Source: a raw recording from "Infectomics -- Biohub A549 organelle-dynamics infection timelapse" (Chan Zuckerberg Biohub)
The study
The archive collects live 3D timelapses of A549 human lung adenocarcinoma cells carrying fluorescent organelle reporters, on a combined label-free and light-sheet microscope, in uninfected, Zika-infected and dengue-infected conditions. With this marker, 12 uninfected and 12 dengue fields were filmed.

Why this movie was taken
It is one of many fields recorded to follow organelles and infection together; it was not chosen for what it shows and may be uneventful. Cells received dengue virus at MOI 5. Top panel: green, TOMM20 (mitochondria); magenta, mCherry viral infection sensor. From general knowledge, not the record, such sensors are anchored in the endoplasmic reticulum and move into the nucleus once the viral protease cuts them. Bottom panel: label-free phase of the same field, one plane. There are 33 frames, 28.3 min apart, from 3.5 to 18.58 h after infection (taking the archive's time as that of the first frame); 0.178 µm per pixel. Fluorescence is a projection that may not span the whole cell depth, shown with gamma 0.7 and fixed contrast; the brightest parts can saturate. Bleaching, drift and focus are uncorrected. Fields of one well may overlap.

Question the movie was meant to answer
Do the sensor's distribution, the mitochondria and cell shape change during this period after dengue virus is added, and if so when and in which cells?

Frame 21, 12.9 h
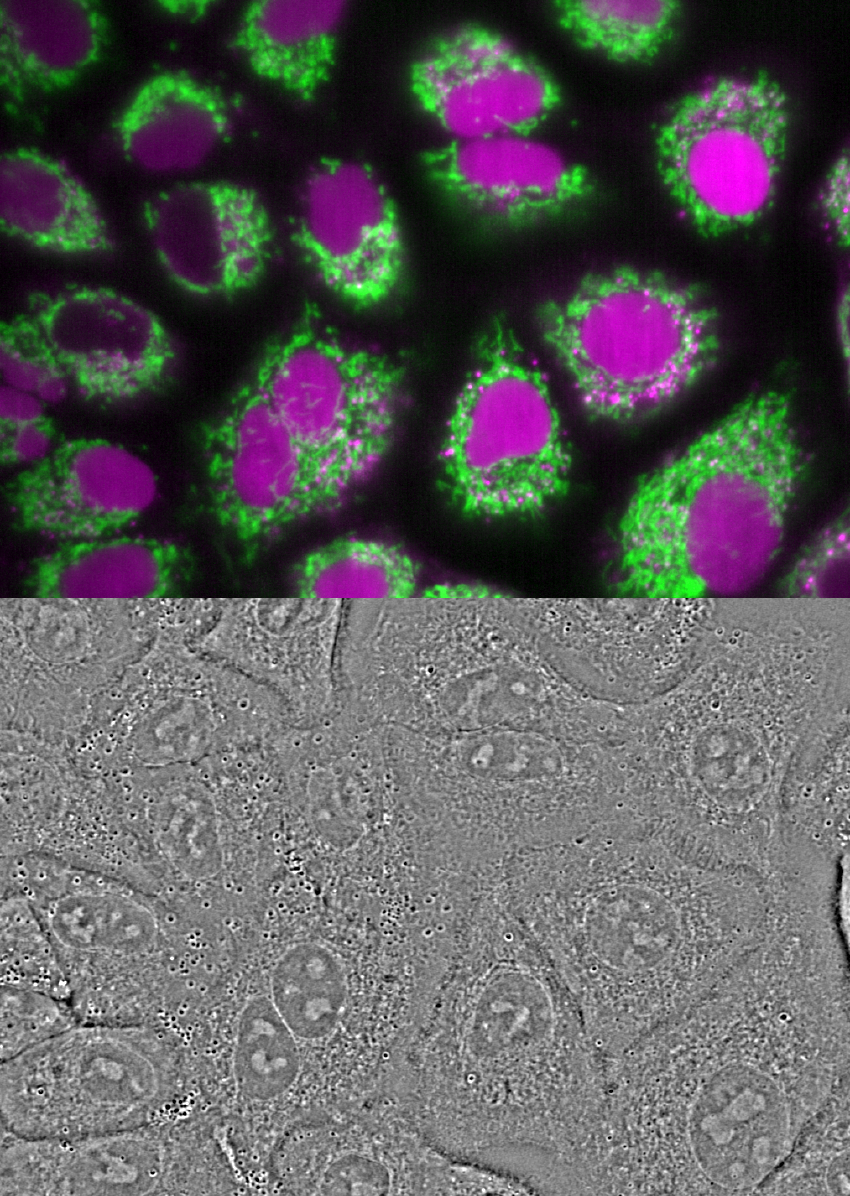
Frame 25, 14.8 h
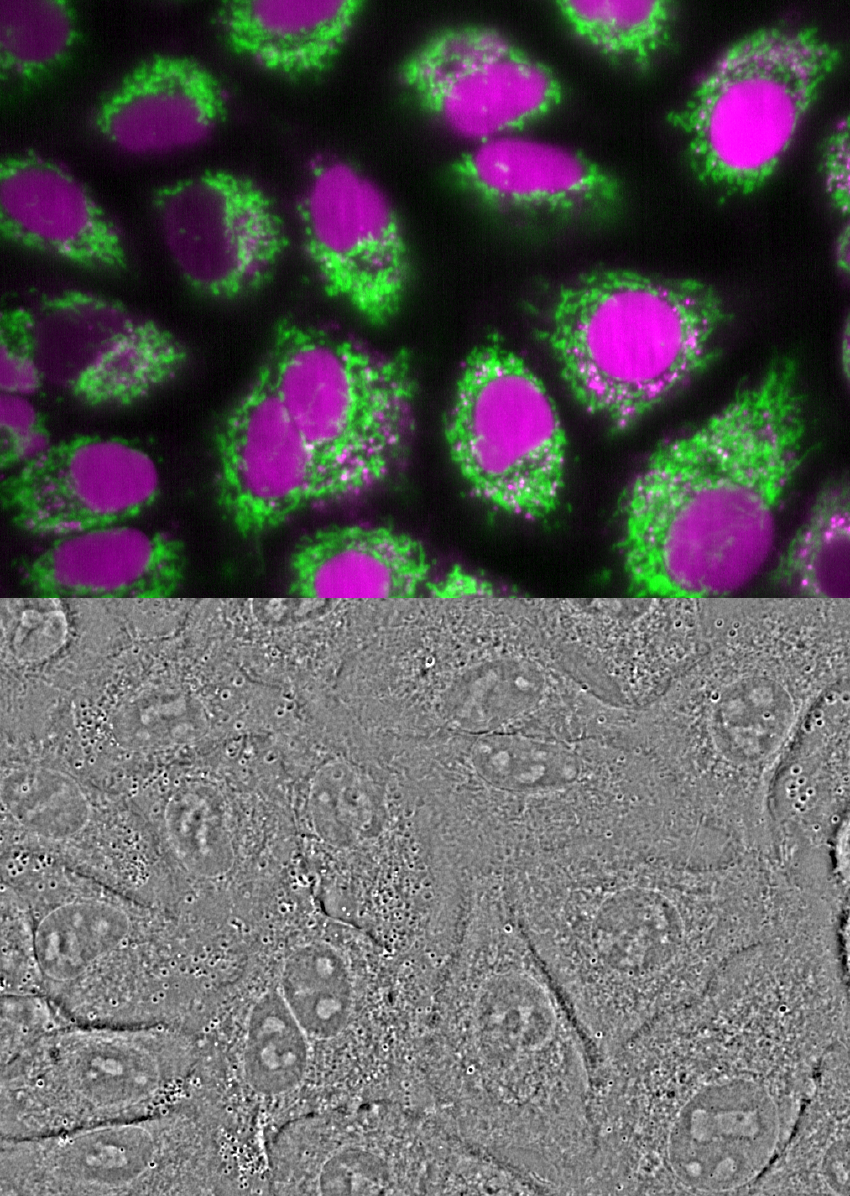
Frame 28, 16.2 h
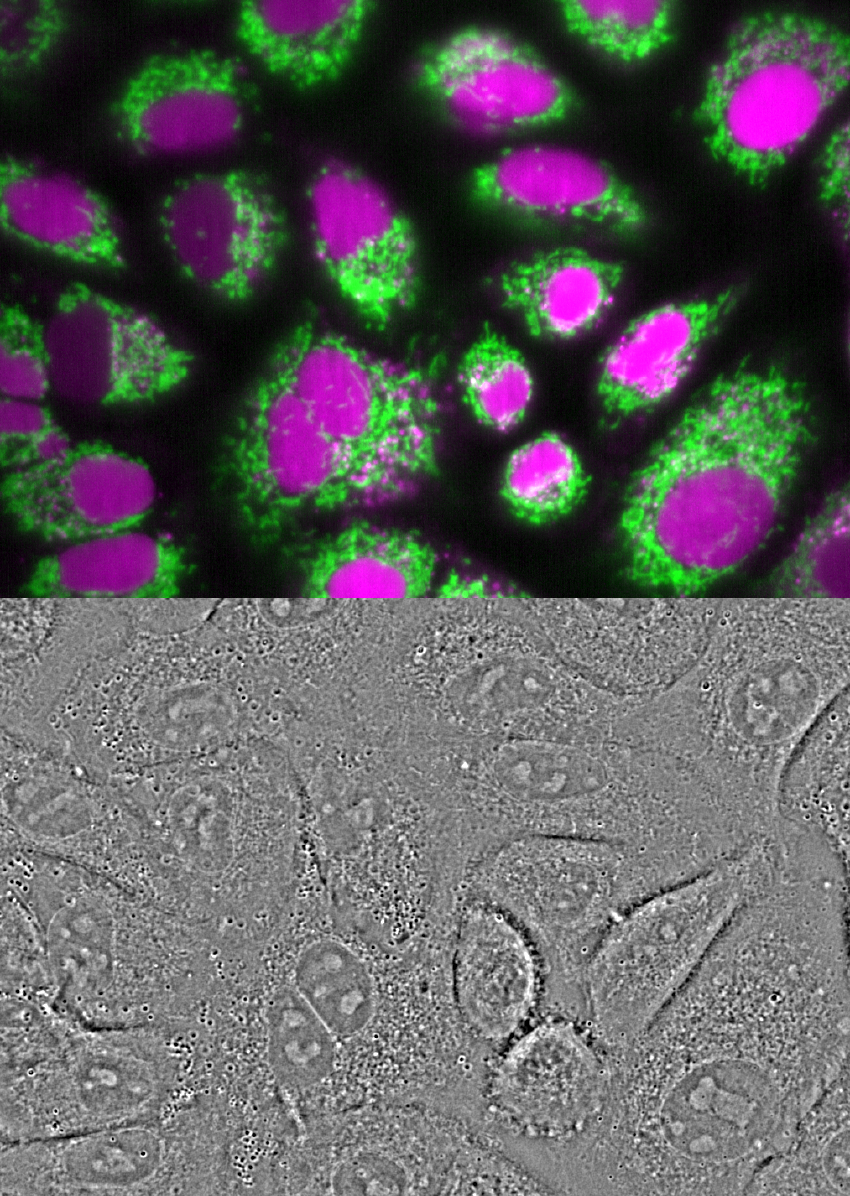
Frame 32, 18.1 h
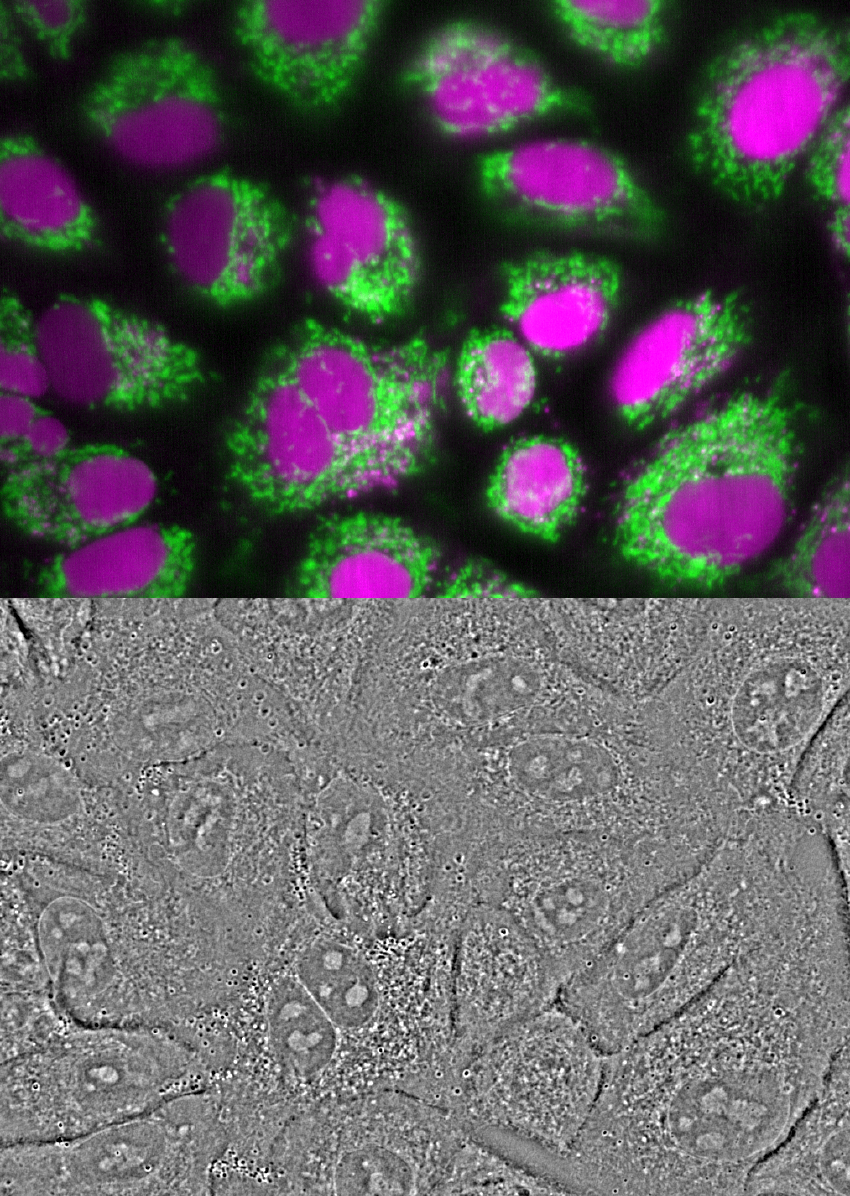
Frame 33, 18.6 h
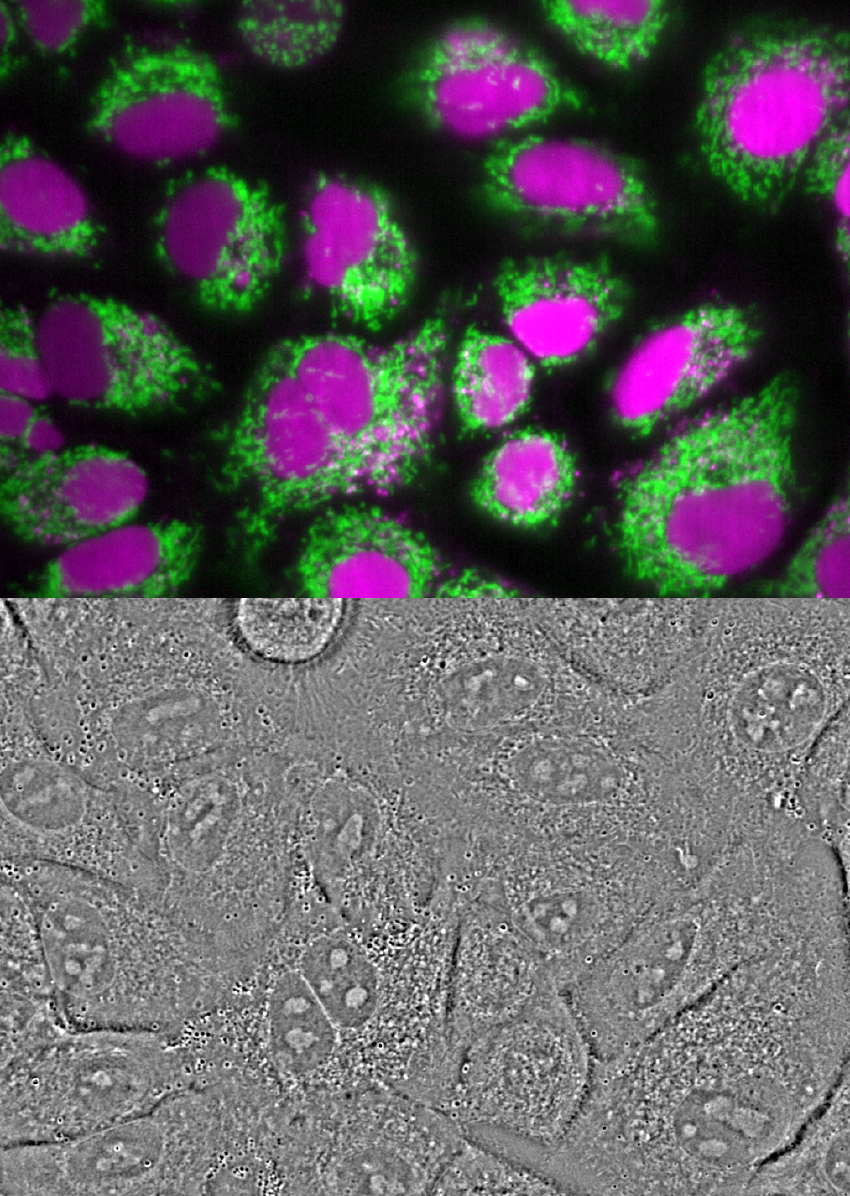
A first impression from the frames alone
Strongly sensor-positive cells complete mitosis at normal speed and rebuild mCherry-filled nuclei within about one frame. Seen: both nuclei are strongly mCherry-positive at 14.8 h. One cell is round at 15.3 h and two by 15.8 h. The other is still spread at 15.3 h and cleaving at 15.8 h. All four daughter nuclei are bright at 16.2 h. The earlier, pre-switch divisions (left-central and upper central cells) also take about one to two frames, so no mitotic delay is visible at this sampling. Inference: hours of probable viral protease activity do not block mitotic entry, spindle function or cytokinesis, and cut sensor, probably with infection, passes to both daughters. The earlier measurement that one pair's nuclei hold about as much mCherry as the mother's favours re-import over new cleavage.

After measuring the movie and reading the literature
Dengue-sensor-positive cells still divide without long delay
Four lung cells whose nuclei had already filled with a dengue infection sensor still rounded up and split in two in under an hour, and the daughter nuclei measured refilled with the sensor within one or two half-hour frames.

The tests that would prove the biology could not be run here: viral stain in daughters, labelled chromosomes at short intervals, blocked protease, raw stacks. What is left is a small, consistent observation.

Two neighbouring dengue-exposed cells with sensor-filled nuclei divided around 15.3-15.8 h. Cell A was round with visible chromosomes in frame 26 and two cells in frame 27; cell B was spread in frame 26 and cleaving in frame 27. A's nuclear signal had reached a plateau by 10.6 h; B's was still rising. With one clear case in each of two other fields of the same well, 4 of 4 positive divisions took 0-1 round frames. About 12 uninfected divisions, counted by eye, took about one. A doubling of the round phase is therefore unlikely in these cells; a half-again delay or a lagging chromosome would be missed. 'Normal speed' is too strong, and only cells that entered mitosis are counted.

The sensor left the nuclear region during mitosis (A 0.73 to 0.22-0.25) and returned to 0.80-0.99 in all four daughters by frame 28; other3 and other5 did the same. Four daughters of two uninfected divisions stayed at 0.05-0.12. Lighting does not explain the change: one neighbour was stable and another drifted up by about a quarter.

Projection, gamma and saturation matter. They cannot create two cells, or the fall and return, since uninfected daughters imaged in the same way stay dark. They can distort amounts: region signal dips when cells are round, B's daughters saturate, and A1's brightness falls as its nucleus spreads. So A's near-equal sums (3858, 4074) do not prove conservation, and later increases speak for some new cleavage. Re-import of sensor already cut remains the likeliest main source, because refilling took one or two frames against about 7 h for first filling; the mechanism is inferred.

Daughters contain cut sensor; whether they contain virus is untested. A's daughters respread slowly, as some early and uninfected pairs also do.

The record has no paper. The nearest opened work uses the same sensor principle in dengue-infected U2OS cells (PMC9640912). Mitotic defects are reported in fixed Zika- and dengue-infected HeLa cells (PMC5303270) and in live Zika-infected neural progenitors (PMC5180086), so infected cells entering mitosis is known. What remains is a modest example, and a caution: reporter-positive cells can increase by division as well as by new infection, and the nuclear signal briefly vanishes in mitosis.

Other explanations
1. Fresh cleavage fills the daughters: less likely as main source, since refilling takes one or two frames against about 7 h for A's first filling, but sums keep rising, so some probably occurs. About 20% as main source.
2. Compaction, thickness or overlying ER in small round daughters: contributes to the peak (A1 falls as it spreads), but measured uninfected daughters stay at 0.05-0.12. About 5% as the whole explanation.
3. Illumination or focus jump: one neighbour stable, one drifting up by about a quarter over frames 25-28, too little for the threefold change. Under 5%.
4. A modest mitotic delay or subtle spindle or centrosome defect: not excluded; 28.3-min frames, n = 4, no chromosome label. About 30%.
5. Selection: only cells that entered mitosis are seen; reduced entry in other positive cells is untested. About 35%.

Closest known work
Nearest opened: PMC9640912 (passages): ER-anchored, NLS-bearing dengue protease reporter filmed every 20 min in U2OS cells; translocation from about 8 h and rising, none in mock. Same sensor principle and timing; the passages returned do not describe division. What is left as new is only the following of four sensor-positive A549 cells through division.
PMC5303270 (passages): ZIKV and DENV-2 in fixed HeLa cells give extra centriolar foci and misplaced spindles, so infected cells do enter mitosis; duration not found in passages read.
PMC5180086 (passages): live H2B imaging of Zika-infected neural progenitors 24-72 h after infection, more abnormal mitoses and death of progeny. Differs in virus, cell type and time; infected cultures dividing was already shown there.
PMC12336820 (passages): orthoflavivirus protease reporter with live imaging; no passage on mitosis returned.
PMC5077699 (abstract only): mitosis is short and remarkably constant in duration.
PMC11054737 (abstract opening only): cells harbouring JEV and dengue subgenomic replicons.

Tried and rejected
Integrated mCherry as a conservation test: rejected because of saturation in B's daughters and projection loss in round cells. Mitotic rate, infected against control: not quantified, too few events and uneven confluence. Dim-positive divisions in other3 (frames 18-19 and 21-22, one round frame each) agree but are not in the count of four. The bottom-edge division in other5 (frames 32-33) and the rounding cell in other3 at frame 33 are cut off and not counted. Searches for division of flavivirus-infected cells found no direct match. Sensorless well B2 was not opened, because positivity cannot be scored there.

